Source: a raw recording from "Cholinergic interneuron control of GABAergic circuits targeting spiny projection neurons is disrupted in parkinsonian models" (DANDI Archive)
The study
The authors compare brain slices from healthy and Parkinson's-model mice to ask how cholinergic interneurons, which release acetylcholine, influence GABAergic interneurons that regulate spiny projection neurons.

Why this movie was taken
It is one of many repeated trials measuring electrically evoked acetylcholine release in control and model mice, not chosen for what it shows. This is a control male C57BL/6 mouse (mouse 2, slice 3, field 2, trial 1); any drug in the bath is not stated in the caption. Two-photon imaging (920 nm) of GRAB-ACh3.0, a membrane sensor that brightens when it binds extracellular acetylcholine, in a 280 µm sagittal slice. Left: fluorescence, fixed contrast. Right: dF/F against the 3 s before the pulse, from -20% (black) to +150% (white). The disc is 50 µm across, 0.13 µm per pixel; black corners and central dot are unscanned. There are 141 frames, about 0.05 s apart, from 0 to 7.19 s. A single electrical pulse is logged at 4.95 s, from a bipolar electrode outside the field. Smoothing over three frames blurs onset timing slightly; fine flicker is photon noise. Motion and bleaching are uncorrected. No structures are labelled.

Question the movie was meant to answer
Does the sensor signal change around a single electrical pulse and, if so, when, where and for how long?

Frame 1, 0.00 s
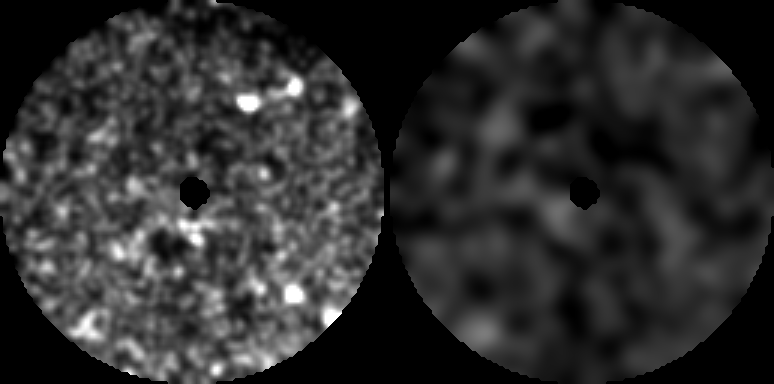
The striatal neuropil is at rest nearly 5 s before the pulse, with no organised acetylcholine release visible. Cholinergic interneurons are only a few percent of striatal neurons, but their axons branch densely among spiny projection neurons and GABAergic interneurons. In other slice work they fire spontaneously at a few hertz and release acetylcholine from many varicosities, and acetylcholinesterase then breaks it down quickly. GRAB-ACh3.0, built on a muscarinic M3 receptor, sits in cell membranes and brightens when it binds extracellular acetylcholine, so it reports transmitter around the membranes rather than interneuron firing itself.

The sensor gives a fine, grainy fluorescence across the 50 µm field, as expected of tangled thin processes too small to resolve. The few intense spots are probably sensor-rich membrane or autofluorescent material, and the small dark gaps probably unlabelled processes or fibres; neither can be identified here. In dF/F most of the tissue stays near baseline, and its weak patches are compatible with photon noise, so they cannot be read as release sites. Any tonic acetylcholine would be hidden within this baseline. The pulse will test whether synchronously excited cholinergic axons, driven directly or through other inputs, raise acetylcholine above it, and how quickly it is cleared.

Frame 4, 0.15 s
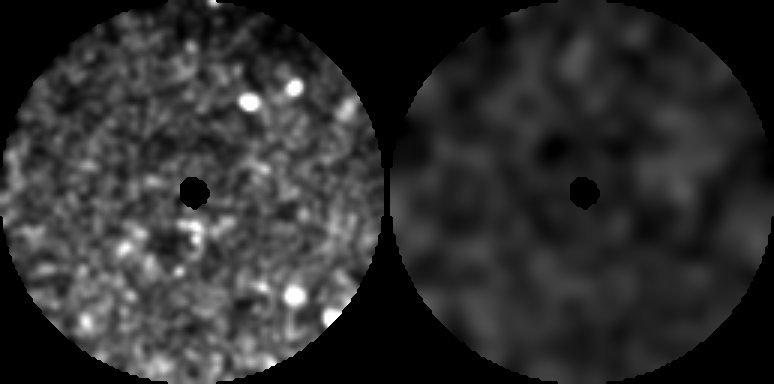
The striatal tissue stays at rest, and no acetylcholine release stands out from the baseline over these 0.15 s. The weak dF/F patches rearrange from frame to frame without growing or spreading from a fixed place, which supports the earlier reading that they are photon noise. The first frame's stronger mottling probably reflects less averaging at the start of the recording, so its fading is not acetylcholine being cleared.

The intense spots and the dark gap a few micrometres wide, with its brighter partial rim, hold their places. They are therefore lasting features of the tissue rather than transient release, though still unidentified. The quiet does not show that the cholinergic interneurons are silent: at a few hertz, a given cell could easily fire no spike in so short a window, and release from single varicosities could be lost in the noise.

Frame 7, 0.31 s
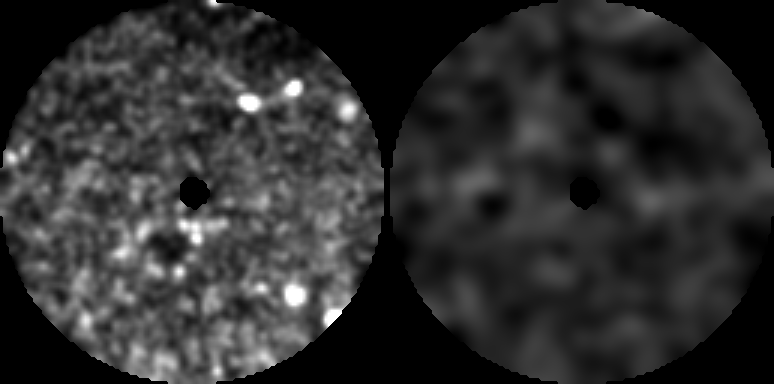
The striatal neuropil remains at rest, still more than 4.5 s before the pulse, with no acetylcholine release that stands out from baseline. Weak dF/F patches last across a few neighbouring frames, but three-frame smoothing alone would produce that persistence. Sensor-dim patches of similar size appear alongside them, as noise around a steady mean would give, whereas release should mainly push GRAB-ACh3.0 upward.

One spot near the tissue edge looks brighter and a faint line seems to run from another, perhaps a thin sensor-bearing process. Neither has a clear dF/F rise to match, so neither counts as release. The unlabelled gap keeps its place with its partial rim, which suggests little tissue movement so far. Spontaneously firing interneurons may still be supplying a steady, low level of acetylcholine, but dF/F, being relative to the pre-pulse mean, cannot show it.

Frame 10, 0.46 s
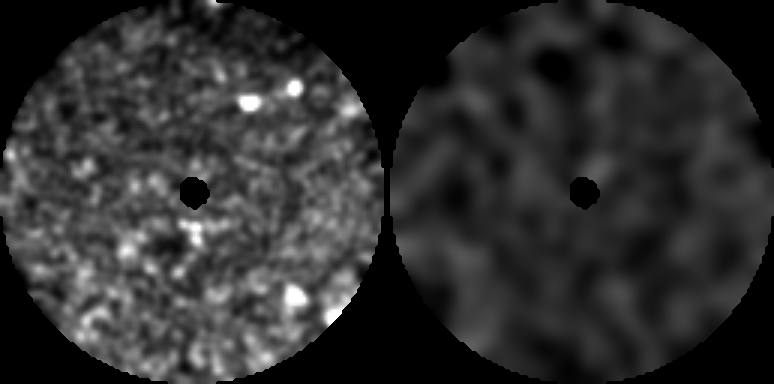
The striatal neuropil stays at its resting level, with no acetylcholine release distinguishable from baseline about 4.5 s before the pulse. The most persistent weak dF/F patch, a few micrometres across, shifts and fades within about 0.15 s. Three-frame smoothing can stretch noise that long. A small spontaneous release from a few varicosities cannot be excluded, but nothing at that place in the fluorescence brightens clearly enough to support it.

The faint line beside one intense spot is no longer distinct, which weakens the earlier suggestion of a sensor-bearing process, and the spot near the tissue edge has dimmed again. The unlabelled gap keeps its place, though its outline is less crisp, probably from noise or a very slight focus change. GRAB-ACh3.0 therefore reports a steady average here, whatever tonic acetylcholine the interneurons may be supplying beneath it.

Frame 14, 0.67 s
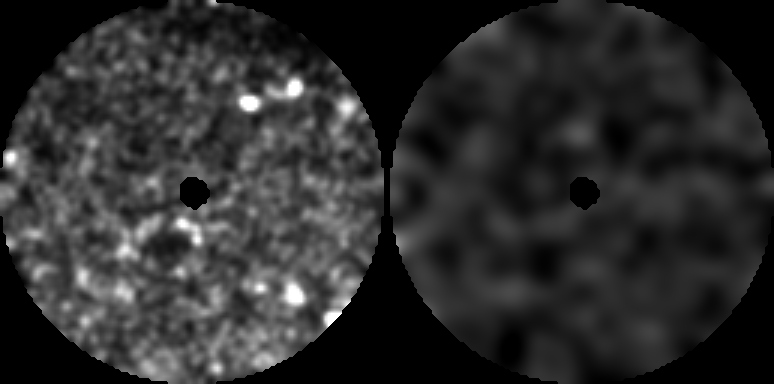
The striatal neuropil stays at rest over these 0.2 s, with no sign of acetylcholine release more than 4 s before the pulse. The clearest weak dF/F patch, near the centre, lasts about 0.1 s without growing or spreading. Smoothed noise can explain that, and nothing at that place in the fluorescence clearly supports local release.

What changes is how clearly structures show. The gap's partial rim sharpens, a faint bridge appears between two neighbouring intense spots, and small spots emerge near the tissue edge and beside another intense spot. Because these scattered features change together while dF/F stays near baseline, a slight focus shift is more likely than acetylcholine binding. The returning bridge revives the idea of a thin sensor-bearing process, which the last note had weakened. The clearer rim suggests sensor-bearing membrane around an unlabelled interior, perhaps a large process, the edge of a cell body or a capillary, but its identity remains open.

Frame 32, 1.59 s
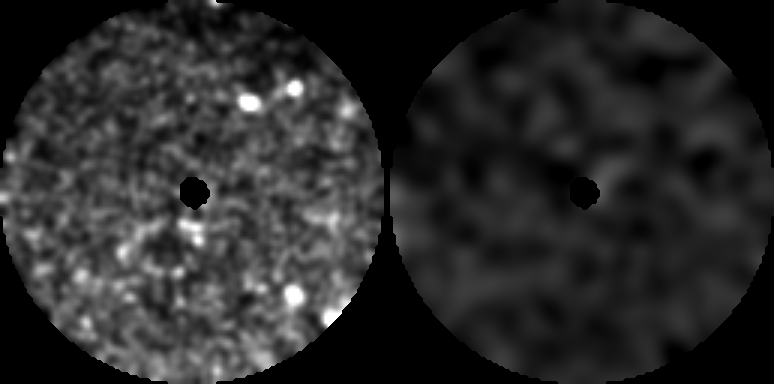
The striatal neuropil stays at rest for another 0.9 s, with no acetylcholine release standing out from baseline. At a few hertz, a cholinergic interneuron would be expected to fire several spikes in this time, so the quiet is more informative than before. If axons here are active, their release is probably too small, too local or too poorly synchronised for GRAB-ACh3.0 to show above the noise. The clearest weak dF/F patch, at 1.44 s, is gone by 1.59 s, and others arise elsewhere without spreading.

These frames precede the 3 s reference window, and the field average sinks slowly through the recording so far, from about 6% above that reference at the start to about 2% above it now. Sensor bleaching is the likely cause, though a gradual fall in tonic acetylcholine would look the same; the decline is too slow and smooth to be clearance after a release. The intense spots and unlabelled gap persist, while the bridge and parts of the rim come and go out of step. That weakens my focus-shift explanation in favour of photon noise and leaves the supposed process unconfirmed.

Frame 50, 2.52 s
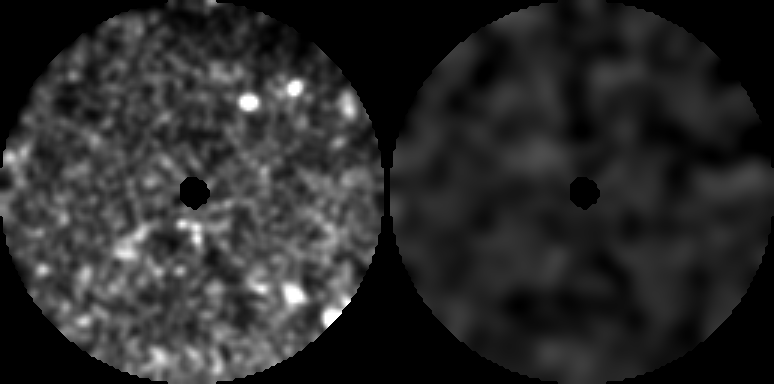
The striatal neuropil remains at rest, with no clear acetylcholine release about 2.4 s before the pulse. A weak dF/F patch at one side of the field appears at 1.75 s and again near the same place at 2.52 s, but is not distinct in the sampled frames between. Repeated release from one group of varicosities could do this. However, the rise is no larger than the flicker elsewhere, and nearby fluorescence shows no matching rise, so noise is the safer reading.

The reference window opens at about 1.95 s, so from here a mean dF/F near zero is partly built in; only departures within the window are informative. The unlabelled gap persists, and its rim looks almost closed at 1.75 s before becoming patchy again. This fits sensor-bearing membrane around a rounded profile, without identifying it. My earlier "tissue edge" was wrong: that boundary is the scan limit, and the neuropil presumably continues beyond it.

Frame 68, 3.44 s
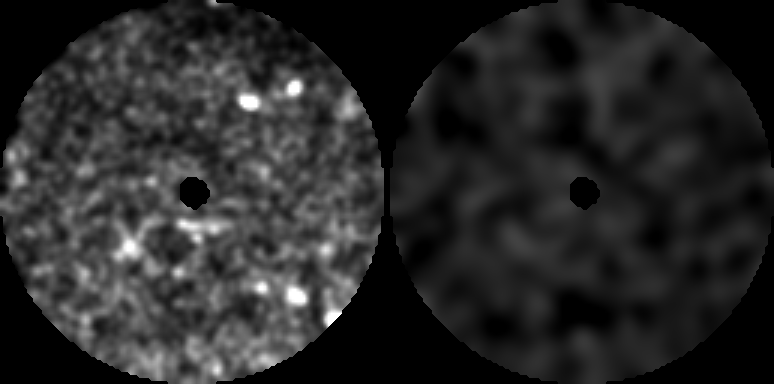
The striatal neuropil stays at rest over these 0.9 s, about 1.5 s before the pulse, with no acetylcholine release standing out from baseline. The weak patch suspected of repeating at one side of the field is gone by 2.67 s and does not clearly return there, which weakens the idea of one group of varicosities releasing repeatedly. Other patches arise and vanish elsewhere, and sensor-dim patches are just as prominent, as expected of noise around a steady mean. Any spontaneous interneuron firing therefore produces no field-wide acetylcholine transient that GRAB-ACh3.0 can resolve here.

The faint bridge between two intense spots returns in the same place around 2.83 to 2.98 s. Repeated appearance there favours a real but dim structure near the detection limit, perhaps a thin process, over pure noise. The unlabelled gap and its rim hold position, so the tissue is stable enough laterally for a later rise to be compared with this baseline.

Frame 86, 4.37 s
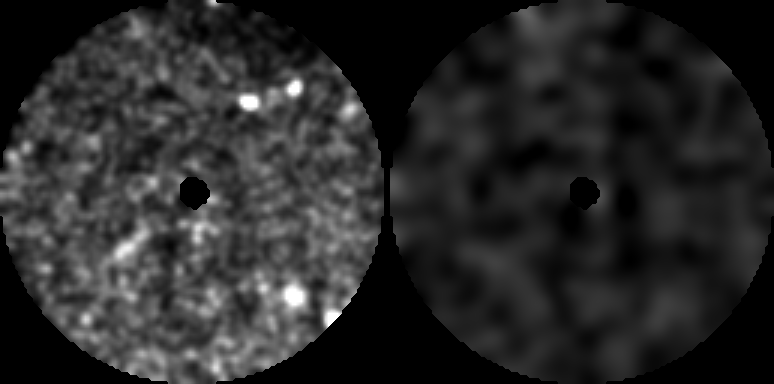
The striatal neuropil is still at rest about 0.6 s before the pulse, with no acetylcholine release standing out from baseline. The strongest local dF/F rise so far in this stretch, a spot a few micrometres across at 3.60 s, has almost gone by 3.75 s. Another, at the scan limit at 4.21 s, has gone by 4.37 s. Release from a small cluster of varicosities could be this brief, but neither rise spreads or recurs, and equally strong sensor-dim patches accompany them, so photon noise suffices.

The faint bridge shows again around 3.60 and 4.06 s, modestly strengthening the case for a dim, fixed process. The membrane beside the unlabelled gap looks like a short streak at 4.37 s and the gap is less crisp, without a matching dF/F rise, so this is not evidence of acetylcholine binding. With no upward drift before the pulse, a later field-wide rise could be attributed to stimulation more confidently.

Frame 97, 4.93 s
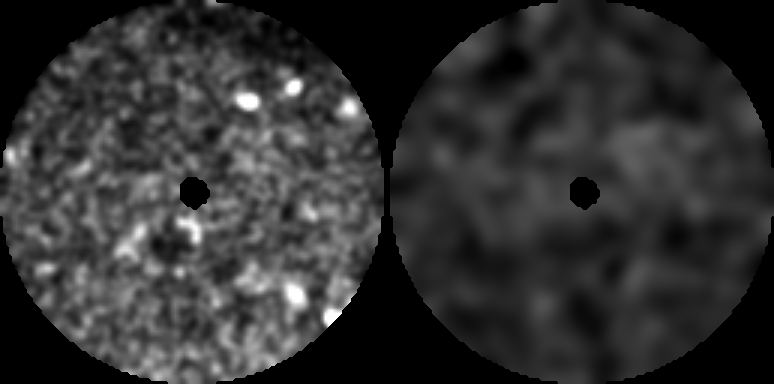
The striatal neuropil stays at rest until about 4.83 s, then acetylcholine begins to rise across the whole field at 4.93 s, at the moment of the pulse. The field average had been sinking slightly, to about 2.5% below the reference, and patches such as one near the centre at 4.47 s came and went. At 4.93 s it reaches about 9% above the reference, roughly seven times its usual fluctuation before the pulse, and about four fifths of the neuropil lies above baseline.

So broad a step is the start of evoked release rather than photon noise. Near-synchronous release from many varicosities is the likely source, because a few active ones would brighten only their surroundings. Although the label precedes the pulse by about 0.02 s, each frame takes about 0.05 s to scan and is blended with the next, so the rise does not show release before stimulation. The rise is about twice as large near the centre (roughly 17%) as toward the scan limit (roughly 8%). Parts of the field are scanned at different moments within a frame, so this is probably scan order rather than transmitter spreading outward.

The unlabelled gap and its partial rim are distinct again in the same place, which supports a fixed structure and argues against the loss of crispness at 4.37 s being lasting movement.

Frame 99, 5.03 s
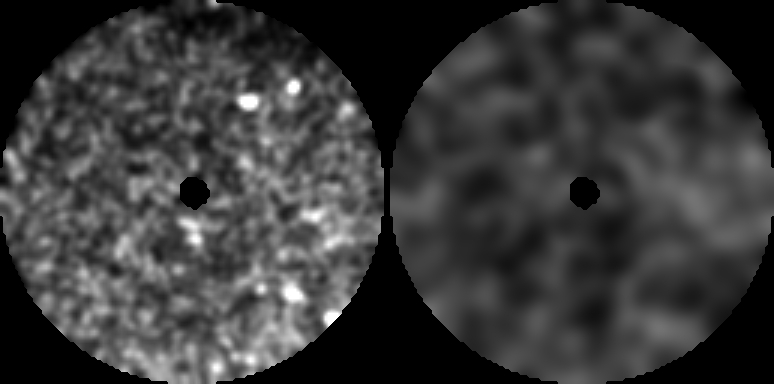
The striatal neuropil now responds clearly to the pulse: acetylcholine rises around membranes throughout the field. GRAB-ACh3.0 reaches its maximum at 4.98 s and holds it at 5.03 s, on average about 18% above the reference and about 20% above the level just before the pulse, with over 90% of the neuropil raised. The peak therefore comes within about 0.1 s of stimulation.

The pulse probably triggered near-synchronous release from many cholinergic varicosities, either by exciting their axons directly or by recruiting inputs to the interneurons. In other striatal slices, electrical stimulation recruits cholinergic fibres with a spatial scale of about 200 µm (PMC10611775), so one 50 µm field can respond as a unit. Every sector brightens, by about 12 to 26%, most strongly on one side. Uneven release, sensor density or breakdown by acetylcholinesterase could grade the response, but the small patches within it still carry photon noise and cannot be mapped to release sites.

The gap's bright rim and the most intense spots hardly share the rise, although clipping of the spots could hide part of it. Their light may therefore come from autofluorescent material or from sensor that acetylcholine does not reach. The rim looks less distinct mainly because the neuropil around it has brightened; there is no measurable sideways movement.

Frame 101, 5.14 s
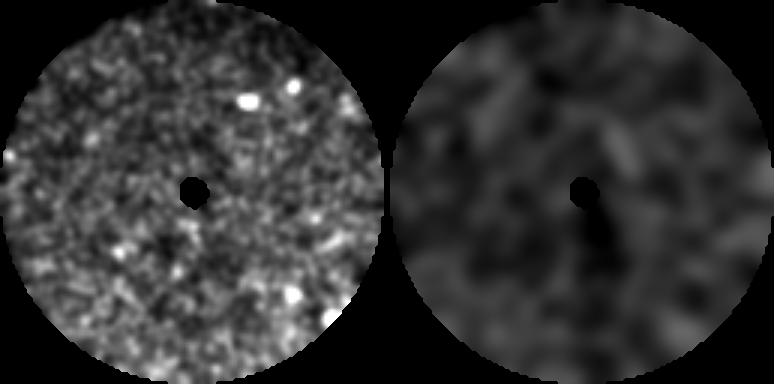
Acetylcholine around the striatal neuropil is now being cleared, and the GRAB-ACh3.0 signal falls quickly but smoothly from its peak. The field average drops from about 18% above the reference at 5.03 s to 14% at 5.09 s and 10% at 5.14 s. About half of the rise is thus lost within 0.15 s of the maximum, yet nearly four fifths of the neuropil is still above baseline.

This fast rise and graded fall over the whole field is what a brief, synchronous release should give: one pulse empties vesicles from many varicosities at once, and acetylcholinesterase and diffusion then remove the transmitter. Noise would not fall away so steadily, and a single-frame stimulation artefact would not leave a tail. Because the sensor must also unbind acetylcholine before it dims, the transmitter itself probably falls at least as fast as the signal.

Local features are less certain. Patches near the scan limit and a streak about 7 µm long near the centre stand out from the declining background, and a sensor-dim wedge lies beside the rim of the gap. The rim itself is about 8 to 10% below its resting brightness, probably through noise or a very slight focus change, so the wedge is not evidence of acetylcholine falling below rest.

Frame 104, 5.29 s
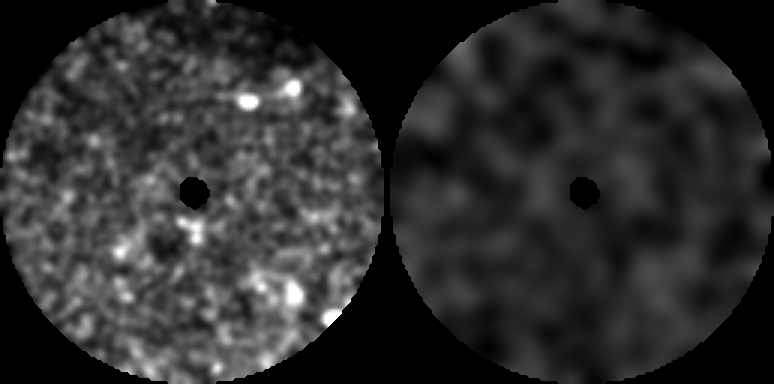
The striatal neuropil continues its return toward rest, with acetylcholine still slightly raised 0.34 s after the pulse. The field average falls from about 8% above the reference at 5.19 s to 7% at 5.24 s and 5% at 5.29 s, so roughly a quarter of the peak rise remains. The central streak shrinks to a small spot by 5.24 s and merges into the background by 5.29 s, while a patch near the scan limit lasts longer without spreading.

The decline is slower now than just after the peak, as expected when transmitter is removed in proportion to what is left and the sensor releases its bound acetylcholine. In other striatal slices, inhibiting acetylcholinesterase left the single-pulse GRAB-ACh3.0 peak unchanged but lengthened its decay and tripled its area (PMC13449880). Breakdown by the enzyme is therefore probably what keeps this signal short, although diffusion and sensor unbinding also contribute. The fast fall argues against a strong acetylcholinesterase inhibitor in the bath.

The sensor-dim wedge disappears as the rim beside the gap brightens again, so it probably marked a temporary loss of rim signal rather than falling acetylcholine.

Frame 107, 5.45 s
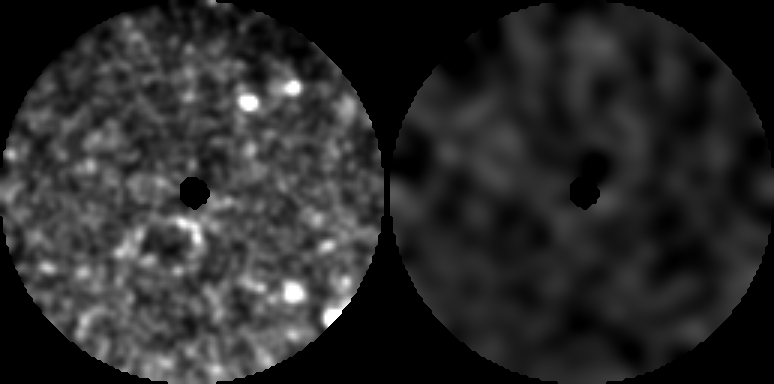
The evoked acetylcholine signal dies away in the striatal neuropil about half a second after the pulse. The field average slips from about 4% above the reference at 5.34 s to 2% at 5.39 s and 1% at 5.45 s. Allowing for the slow downward drift seen before the pulse, a remainder of perhaps 3% may persist, close to the limit of what the noise allows. No second wave of release follows. One synchronous volley from the cholinergic axons, cleared within about 0.5 s, is enough to explain the whole time course.

The longer-lasting patch at the scan limit is gone by 5.39 s and that area turns sensor-dim, so it was probably flicker on top of the general decline. Weak patches still arise elsewhere, and a dim spot near the centre lasts through 5.45 s. Smoothed noise can account for it, so it is not evidence of a pause in interneuron firing.

The rim around the gap becomes an almost closed ring, roughly 10 µm across, without a matching dF/F rise. As the neuropil dims, the rim simply stands out again, which strengthens the case for a fixed border around an unlabelled interior, perhaps a small cell body or a capillary, rather than local acetylcholine binding.

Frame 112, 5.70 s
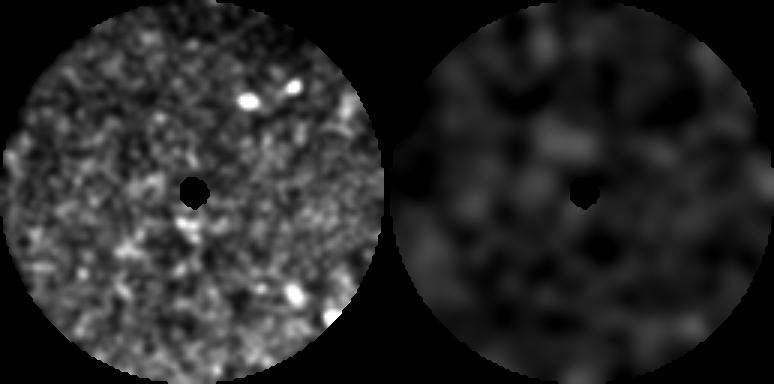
The striatal neuropil is back at its resting level by 0.75 s after the pulse. The field average is still about 1% above the reference at 5.50 to 5.55 s, crosses it at 5.60 s and lies about 1% below it at 5.70 s, where the slow pre-pulse drift would place it. The evoked acetylcholine has therefore been cleared, within about 0.6 s, and no late or second response appears.

One weak dF/F patch deserves caution: it emerges near the centre at 5.55 s and strengthens to about 8 µm long by 5.70 s, outlasting what smoothing one noisy frame would produce. Spontaneous release from a few varicosities, perhaps during resumed interneuron firing, could do this. Fluorescence at that place is raised by about a third or more for several frames, only slightly beyond the strongest local excursion of similar length during rest, and equally large dim excursions occur. Another patch at the scan limit, at least as bright at 5.60 s, is gone by 5.70 s, so noise remains likelier. The dim spot nearby has also recovered by 5.60 s, supporting its reading as flicker.

The rim breaks into fragments again while the gap stays put, so its nearly closed outline at 5.45 s was weaker evidence for a complete membrane ring than I suggested.

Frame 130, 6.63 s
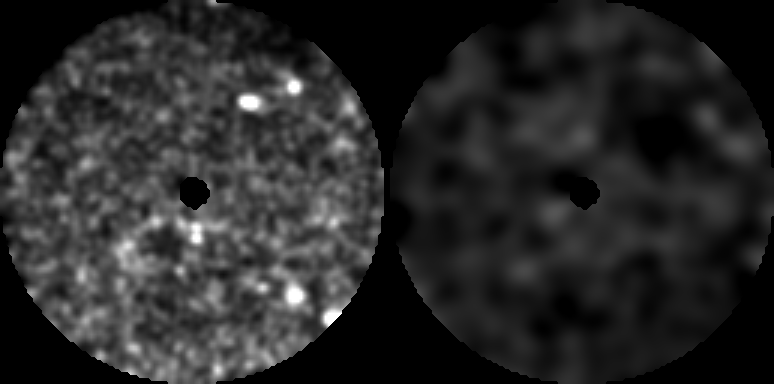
The striatal neuropil stays near its resting level to about 1.7 s after the pulse, with neither a second acetylcholine rise nor a clear lasting fall. The field average lies between 0 and about 3% below the reference, which continues the slow decline present before the pulse and probably reflects bleaching. In other work, stimulation can be followed by a pause in cholinergic interneuron firing. No dimming beyond that drift is evident, so any pause, or any tonic acetylcholine it removed, was too small to resolve.

The central patch I treated cautiously at 5.70 s shrinks by 5.86 s and is nearly gone by 6.01 s, without spreading. A weak, broader patch overlaps that place at 6.63 s, but sensor-dim areas are as prominent, so repeated local release is unproven. Another patch near the scan limit recurs between 5.86 and 6.47 s, then fades. Local spontaneous release could do this, but its size stays within the range of local flicker seen before the pulse.

The bridge is clear at 6.16 and 6.47 s, again favouring a dim, fixed structure. The gap also holds its place, so lateral movement is not distorting the recovery.

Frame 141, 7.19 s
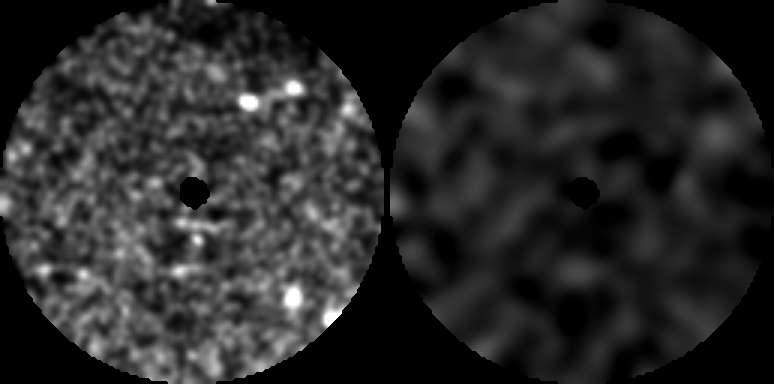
The striatal neuropil ends the recording near its resting level, 2.2 s after the pulse, with no second acetylcholine rise. The field average dips to about 5% below the reference near 7.04 s and returns to within 1% by 7.19 s. Part of this is the slow drift, and the rest is too brief to count as a lasting fall in tonic acetylcholine. A weak dF/F patch near the centre at 6.63 s changes shape and position through 6.99 s and loses distinctness by 7.09 s. It overlaps the place of the 5.70 s patch, so spontaneous release from a few varicosities could contribute, but noise suffices. The stronger mottling at 7.19 s has dim areas as well as bright ones, and probably reflects less averaging at the recording's end.

The bridge persists from about 6.83 s and is clear at 7.19 s, good support for a fixed, dim structure, while the rim breaks into short streaks with no matching dF/F rise.

The field-wide rise from 4.93 s, with its peak at 4.98 to 5.03 s and its decay to rest by about 5.6 s, therefore stands as a single evoked acetylcholine transient. The pulse released acetylcholine once, and the tissue cleared it without a lasting change in tone that this sensor can resolve. The trial does not show which inputs or axons the pulse excited.

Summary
In the striatum, sparse cholinergic interneurons supply acetylcholine to dense neuropil through highly branched axons, and acetylcholinesterase rapidly clears it. GRAB-ACh3.0 reports acetylcholine reaching sensor-bearing membranes, not interneuron spikes.

From 0 to about 4.83 s the neuropil stayed at rest, apart from a slow decline of roughly 8% that is probably bleaching. Small patches rose and fell without spreading, beside equally prominent dim ones, as photon noise would produce. Spontaneous release from a few varicosities could be hidden among them, and dF/F cannot show steady tonic acetylcholine. At the pulse, logged at 4.95 s, acetylcholine rose across the whole field: the average reached about 9% at 4.93 s (early because of frame blending and scan time) and peaked at about 18% at 4.98 to 5.03 s. It then fell smoothly, to 10% at 5.14 s, 5% at 5.29 s and 1% at 5.45 s, and was back at rest by about 5.6 s. The fall fits one synchronous release followed by clearance. In other striatal slices, blocking acetylcholinesterase prolongs this signal without changing its single-pulse peak (PMC13449880), so the enzyme probably sets much of the speed here. No second rise or lasting fall followed through 7.19 s.

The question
Yes, the sensor signal changes. When: it begins with the pulse and peaks within about 0.1 s. Where: throughout the 50 µm field, with over 90% of the neuropil raised at the peak and every sector up by roughly 12 to 28%, strongest on one side. The centre leads the margin by about a frame, but it does so in five other trials as well, so this is probably scan order rather than spread. How long: about half of the rise is gone 0.15 s after the peak, the decay time constant is about 0.27 s, and the signal is at rest about 0.6 s after the pulse. The peak is about 14 times the usual pre-pulse fluctuation of the field average, although it is easily missed by eye because it uses little of the display range. It is the smallest of five control trials compared (the others peak at about 23 to 95%), with a similarly fast time course. Lower sensor expression, a more distant electrode, fewer recruited axons or an unstated drug could each explain the small size; this trial cannot separate them, nor direct axon excitation from recruited inputs.

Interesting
1. An unlabelled gap about 4 µm wide keeps its place, with a patchy, brighter rim about 10 µm across (clear at 0.67 s, fragmented at 7.19 s). It could be a small cell body, large process or capillary. The rim rose only about 8% at the pulse and then dipped, while the neuropil rose about 20%, so its light may be partly autofluorescence or sensor that acetylcholine does not reach. I am confident that it is fixed, but not of its identity. A z-stack with nuclear and vessel dyes and spectral imaging would test this.

2. A faint bridge joins two intense spots about 6 µm apart (clear at 0.67 and 7.19 s), and it is brighter than its flanks in every frame. It may be a thin process with two swellings, or autofluorescent material; the spots show no rise at the pulse, though they are partly clipped. Confidence in a fixed structure is high; in a neurite, low. Spectral imaging, less clipped recordings and a cholinergic axon label would help.

3. One zone beside the scan limit stays dimmer than the surrounding neuropil throughout, yet brightens at the pulse by a similar fraction (about 16 to 24%). The little sensor signal there does respond to acetylcholine, so a fibre bundle with few sensor-bearing membranes, weak expression or uneven illumination fits better than unresponsive tissue. Confidence in its biological origin is low. Shifting the field and staining myelin would separate these.

